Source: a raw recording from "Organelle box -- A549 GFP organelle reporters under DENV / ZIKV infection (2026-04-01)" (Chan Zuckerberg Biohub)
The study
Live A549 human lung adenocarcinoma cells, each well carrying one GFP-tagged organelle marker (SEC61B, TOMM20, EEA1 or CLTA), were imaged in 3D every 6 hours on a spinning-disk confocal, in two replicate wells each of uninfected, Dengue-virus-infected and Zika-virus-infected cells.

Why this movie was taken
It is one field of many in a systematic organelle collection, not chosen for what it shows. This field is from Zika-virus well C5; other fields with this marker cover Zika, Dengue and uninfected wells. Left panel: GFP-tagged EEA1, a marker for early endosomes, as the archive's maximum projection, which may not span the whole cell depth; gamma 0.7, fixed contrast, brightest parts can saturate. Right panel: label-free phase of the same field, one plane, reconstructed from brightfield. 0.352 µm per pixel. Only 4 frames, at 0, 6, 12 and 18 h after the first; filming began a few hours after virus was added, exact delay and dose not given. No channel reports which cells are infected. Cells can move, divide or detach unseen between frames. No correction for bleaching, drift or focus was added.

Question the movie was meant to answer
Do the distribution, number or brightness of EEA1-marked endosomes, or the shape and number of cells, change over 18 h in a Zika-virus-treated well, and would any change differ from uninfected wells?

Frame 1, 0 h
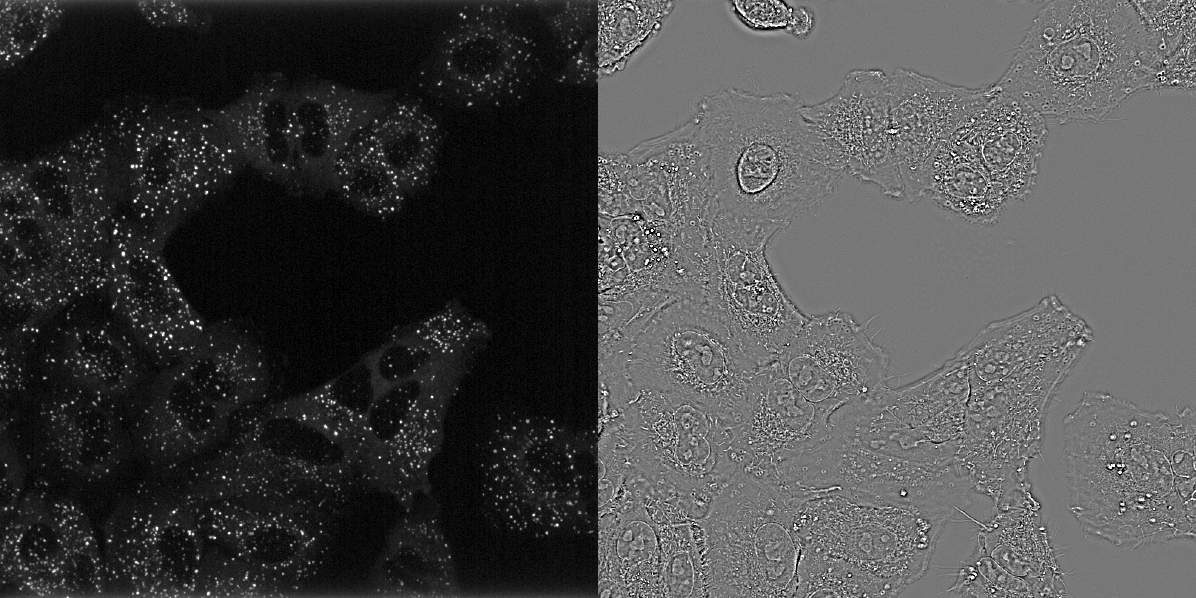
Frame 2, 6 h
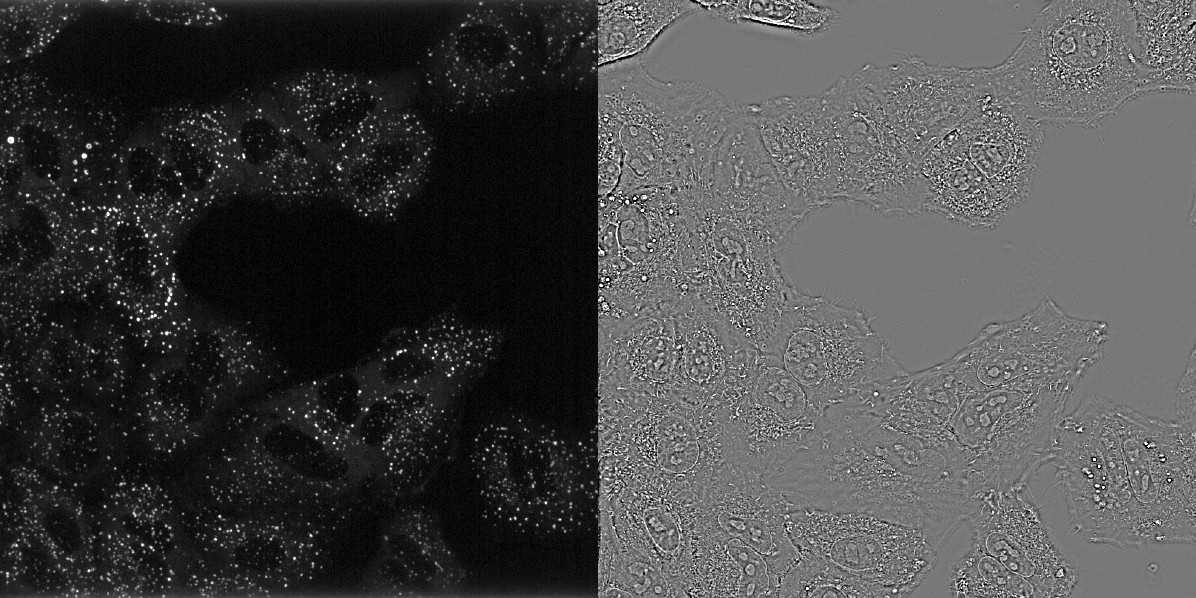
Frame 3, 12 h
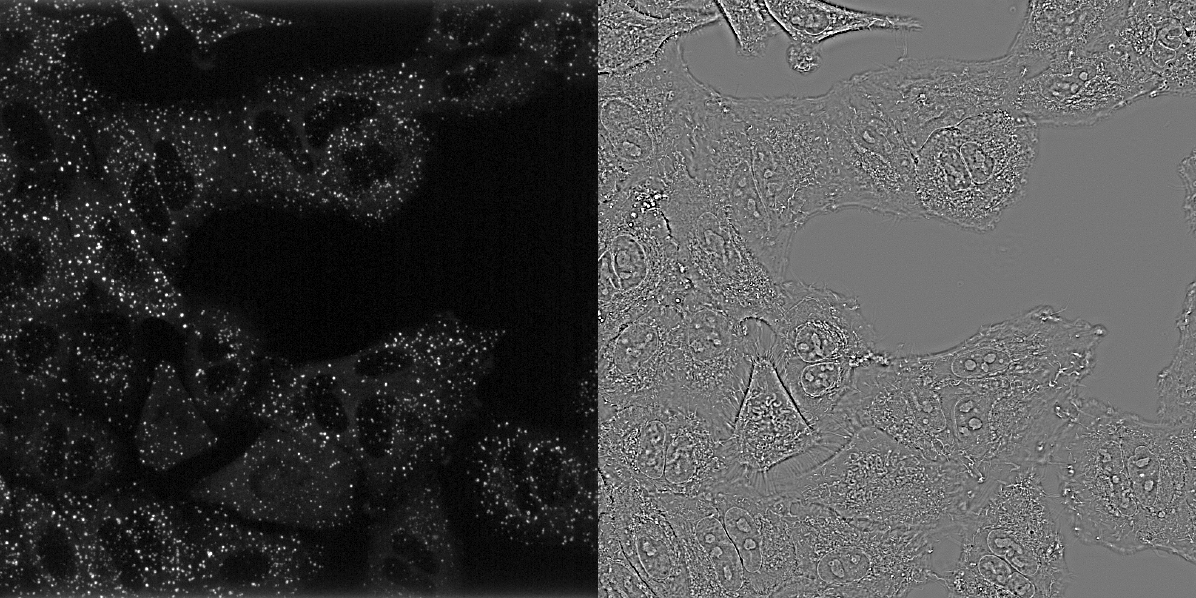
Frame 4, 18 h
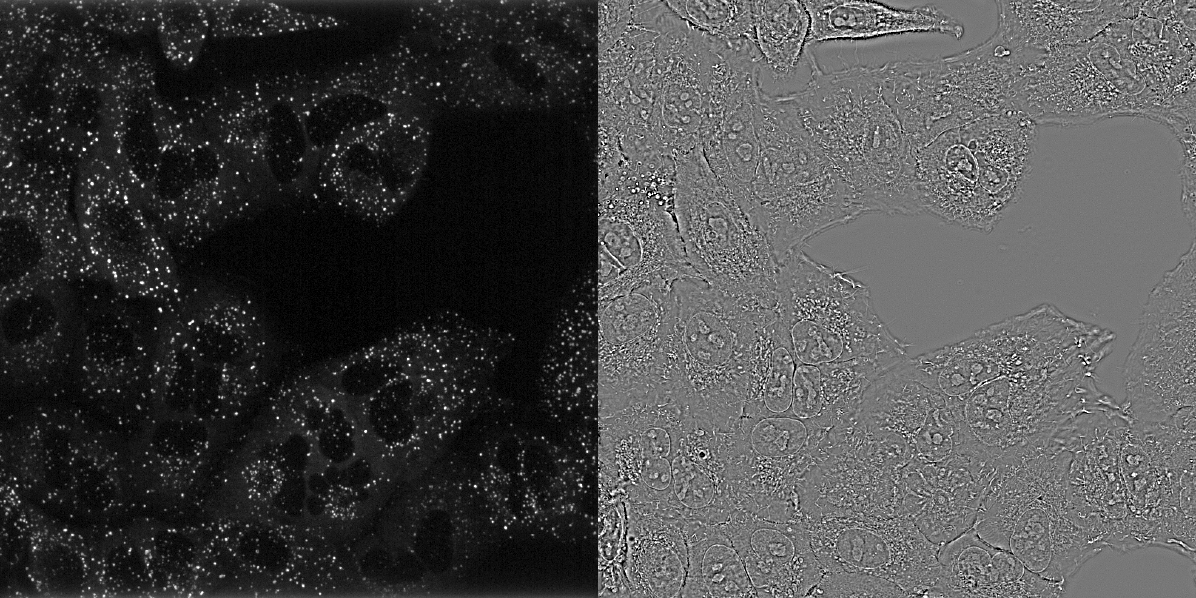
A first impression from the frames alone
A cell that lost nuclear exclusion while staying flat is replaced by two endosome clusters among several nucleus-like EEA1-free areas of unequal size. Seen: at 12 h the broad cell has diffuse EEA1 across its nuclear area and stays widely spread. At 18 h the same territory holds two bright EEA1 clusters with several rounded or lobed EEA1-free areas, some much smaller than a normal nucleus. Established: mitotic rounding gives the spindle room, and limited rounding is known to favour spindle and segregation errors. EEA1 endosomes gather near centrosomes on microtubules. Inference: this cell may have entered mitosis without rounding and left it with fragmented or multiple nuclei, its endosomes marking two separate microtubule centres. The possible chain from flat mitosis to abnormal nuclei is more specific than simple division. A viral cause is only a guess, as A549 cells are tumour cells. Overlapping cells, or large EEA1-free vacuoles, would look similar.

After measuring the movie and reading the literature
Flat cell may have divided into fragmented nuclei
In one broad, flat-looking lung cancer cell the nuclear border vanished at 12 h, and six hours later its place held one lobed and about five small nucleus-like areas, most likely after a faulty division, though DNA was not imaged and neither flatness nor Zika virus is shown to be the cause.

First, what cannot be tested. DNA, centrosomes, infection and cell height were not imaged, and nothing was recorded between 12 and 18 h. This is one event in six movies.

Much of the observation holds. A broad cell with one long EEA1-free nucleus at 0 and 6 h has nearly lost that exclusion at 12 h, and phase shows no nuclear rim. Mitosis is the best reading (inference). Its footprint, 1,143 µm², is about three times that of three complete mitotic-looking cells (325-424 µm²). However, a frame-cut cell in another Zika field already shows 578 µm², so the true range is wider. The cell had also partly retracted; "broad" is seen, "flat" is inferred.

At 18 h the territory holds a lobed body of 189 µm² and, on the right, about five small bodies in a rosette. They stand out from their surroundings like the lobed body, but are 1.1-1.8 times brighter than two neighbouring nuclei. The neighbours' three nuclei remain accounted for. The likeliest account is a division that left one lobed and one fragmented nucleus.

The two EEA1 clusters are weaker evidence than they look. The left is the densest in its frame, but equally dense spots occur in every movie; the right ranks 15 of 48. A pair at 0 h in this field shows the same focus-nucleus-nucleus-focus order with nearly whole nuclei. The clusters fit normal division; only fragmentation is odd.

I also saw a faint C-shaped dark arc at 12 h that could be scattered chromosomes, where a rounded cell shows one straight plate. It exceeds most of the cell's own cytoplasm (0.149 against 0.020 dark) but not its right edge, nor the same cell's interphase cytoplasm (0.18-0.26). It stays tentative.

Maximum projection could stack neighbours into a false cluster, six-hour sampling could hide replacement, and spot removal could exaggerate the arc. The 18 h bodies are visible before any filtering.

Cause is open. A large, abnormal tumour cell could both spread widely and divide badly. Small dark bodies also occur without this mitosis: one sat beside a neighbour's nucleus at 12 and 18 h. No full sequence was seen in 0 of 5 other movies, two uninfected, but the count failed as a test. Nothing ties the event to Zika.

No paper comes with the archive. Nearest opened is PMC7063569: poor rounding under gels breaks spindles. PMC9106588 shows it without gels, and PMC5303270 links Zika to multipolar spindles in other cells. What remains new is one possible unconfined A549 example. The archived z-stack and virtual nuclear stain are the next check.

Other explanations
Already large or abnormal tumour cell with a multipolar or disorganised spindle, broad footprint a by-product: about 45% as primary cause. For: large footprint, unequal bodies. Against: no pole count; arc not secure. Same outcome, different cause.
Ordinary early-G1 lobed nuclei still smoothing out: about 17%. For: the mildly lobed 0 h pair. Against: about five separate bodies on one side.
Overlapping or incoming cells: about 10%. Against: three neighbour nuclei accounted for. A projection cannot exclude it.
EEA1-free vacuoles: about 6%. For: bodies slightly brighter than nuclei, no DNA label. Against: rim-like phase lines without a strongly refractile edge, rosette around an EEA1 focus.
Zika-driven centriole defects: about 5%. Known in HeLa and CHME-5; no infection label here.
Focus, saturation or display artefact: under 3% for the 18 h bodies (neighbouring nuclei sharp in the same frame), but perhaps 35% for the 12 h arc.

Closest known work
NEAREST OPENED: PMC7063569 (passages). Limiting mitotic rounding causes spindle and segregation defects; under stiff gels spindles often fracture into three poles; cancer cells are said to suffer more. Same: poor rounding linked to faulty division. Differs: imposed gel, MCF10A, live counts. Left as new here: only one possible unconfined A549 example seen through EEA1 exclusion.
PMC9106588 (passages opened): kindlin-mutant fibroblasts stay flat in mitosis, with aberrant spindles and polyploidy. Differs: engineered mutation, stained spindles.
PMC5303270 (passages opened): Zika gives extra centriolar foci and multipolar spindles in HeLa and CHME-5, not multipolar in RPE-1; similar phenotypes with dengue in HeLa. A549 did not appear in the passages returned; virus was stained there.
PMC6163544 (passages opened): RAB5 endosomes gather at poles before nuclear breakdown; EEA1 is reduced on spindle-associated ones. Passages do not cover early-G1 EEA1 foci.
PMC7158149 (abstract only): enlarged astrocytes with scattered chromosomes and micronuclei, possibly from shape constraints.
PMC13325660, PMC2851613 (abstracts only): spontaneous multipolar mitosis; micronuclei arising after mitosis.

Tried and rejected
Automatic small-body count: flagged gaps and endosome-free patches, split or merged the rosette; no conclusion on rate.
Automatic footprints: 968-1,655 µm² for this cell, leaking into neighbours; replaced by hand outlines.
Random-position density test: replaced by ranking against all local maxima in 24 frames, which made the right focus ordinary.
Dark arc as chromosomes: kept only as tentative after the null. The largest dark piece in the cell, 35 µm², lay at its edge, not in the arc.
V-shaped shadow in the triangular cell (71 µm²) as a tripolar plate: three nuclei lie near by at 18 h, but lineage cannot be followed.
Search for rosettes in controls: by eye only, crowded fields, so a miss is possible.

